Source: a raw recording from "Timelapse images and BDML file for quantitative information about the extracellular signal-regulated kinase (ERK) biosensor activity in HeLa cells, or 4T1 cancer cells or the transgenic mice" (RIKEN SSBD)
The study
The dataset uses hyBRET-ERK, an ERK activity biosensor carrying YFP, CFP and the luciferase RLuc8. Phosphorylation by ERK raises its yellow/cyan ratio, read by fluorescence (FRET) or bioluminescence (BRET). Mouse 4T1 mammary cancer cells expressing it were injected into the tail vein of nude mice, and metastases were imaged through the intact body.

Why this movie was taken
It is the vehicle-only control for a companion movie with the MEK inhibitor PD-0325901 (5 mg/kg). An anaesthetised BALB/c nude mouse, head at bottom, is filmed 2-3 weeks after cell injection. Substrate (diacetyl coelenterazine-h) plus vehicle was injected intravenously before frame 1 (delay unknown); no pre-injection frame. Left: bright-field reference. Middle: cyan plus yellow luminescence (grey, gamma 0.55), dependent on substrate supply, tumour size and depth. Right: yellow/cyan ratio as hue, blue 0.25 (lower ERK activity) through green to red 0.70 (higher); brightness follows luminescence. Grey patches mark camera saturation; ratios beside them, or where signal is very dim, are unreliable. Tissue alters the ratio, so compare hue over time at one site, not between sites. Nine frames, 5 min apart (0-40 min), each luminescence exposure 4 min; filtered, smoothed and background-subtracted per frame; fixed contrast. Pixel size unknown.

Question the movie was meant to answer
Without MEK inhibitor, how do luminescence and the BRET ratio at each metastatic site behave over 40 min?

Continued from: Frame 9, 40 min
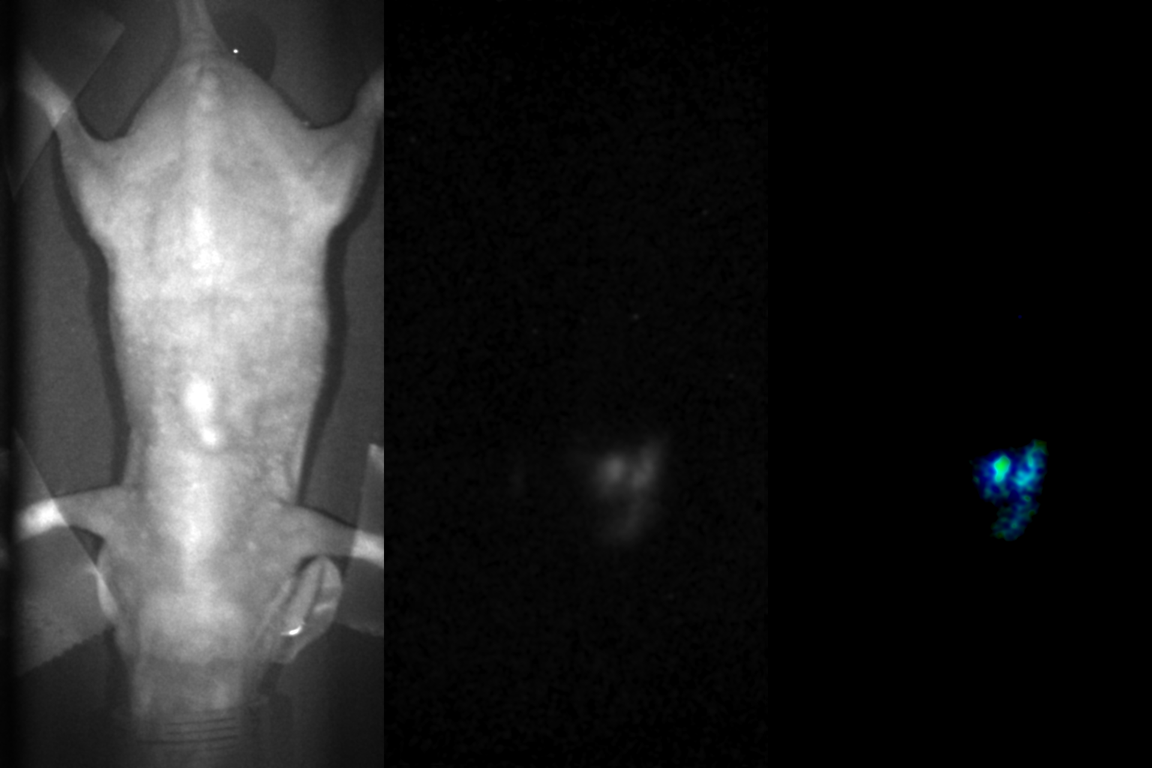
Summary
4T1 metastases in a living mouse report ERK signalling through hyBRET-ERK. RLuc8 oxidises blood-delivered substrate, and ERK phosphorylation passes more of its energy to YFP, raising the yellow/cyan ratio. MEK input and phosphatase removal set that ratio, while light mainly follows substrate, oxygen, perfusion and viable tumour.

At 0 min colonies already glow in the chest, pelvis and near the neck. The central chest colony brightens into saturation by 5 min, nearly leaves it at 15, is saturated again at 20-30 and leaves it at 35. The lateral chest colony leaves saturation by 10 min. Pelvic light falls to about a third by 25 min, and the neck focus more than doubles by 5 min. Sites across the body brighten together at 30 min, the neck focus most, then all lose about half their light at 35. Chest ratios drift only slightly lower meanwhile. The single pelvic core and the pair's tail-side lobe mostly read higher at 5-30 min than at 0, the tail-side lobe most consistently. At 40 min nearly all colonies go dark, possibly through circulatory or respiratory failure.

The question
Partly answered. From 0 to 35 min, light fluctuates, partly separately at each site and partly together (30 and 35 min), while readable chest ratios stay broadly steady with a slow decline, from roughly 0.47 to 0.44 at the brighter sites. The lateral core falls from about 0.59 at 10 min to 0.54 at 35, and the neck focus stays high. The central core reads much the same at 35 min as at 15 although far dimmer. In the companion inhibitor animal, comparable chest sites fall from about 0.48 to 0.41 within 10 min and to 0.37 by 40, and pelvic sites fall too; the vehicle animal shows no such early, body-wide fall. Whether its slow chest drift is a small loss of ERK activity or a change in where the light comes from is unresolved. Pelvic ratios are ambiguous, and saturation hides the central core for much of the movie. At 40 min the ratio is lost at nearly every site, so the full 40 min baseline is incomplete. One mouse per condition and no pre-injection frame limit the conclusion.

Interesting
1. Nearly all colonies go dark at 40 min, yet a small core beside the central chest colony keeps all its light, and apparent urine appears near the tail. Luciferases need oxygen (PMC4092138), so sudden hypoxia or death could explain this, with air-filled lung sustaining the residue; air injection revived firefly luciferase light in a tumour after death (PMC3723249). The loss is clear, but the cause is a guess; the spared core makes a simple exposure fault unlikely. The inhibitor animal shows no such loss. Recording heartbeat, breathing and oxygen saturation, and giving fresh substrate and oxygen, would test it.

2. Neighbouring chest colonies change in opposite directions early: the central one brightens as the lateral one dims, and two smaller foci on the other side roughly double and halve. At 25 min one outer chest focus halves alone. Uneven perfusion or substrate uptake is likely; I am moderately sure. A circulating perfusion dye imaged alongside the luminescence would test this.

3. Pelvic cores read higher while their surrounding diffuse light fades. This could be local ERK activation, or light coming increasingly from deeper tissue; my confidence in ERK activation is low. A phosphorylation-dead sensor would separate these, supported by phospho-ERK staining of timed tissue samples.

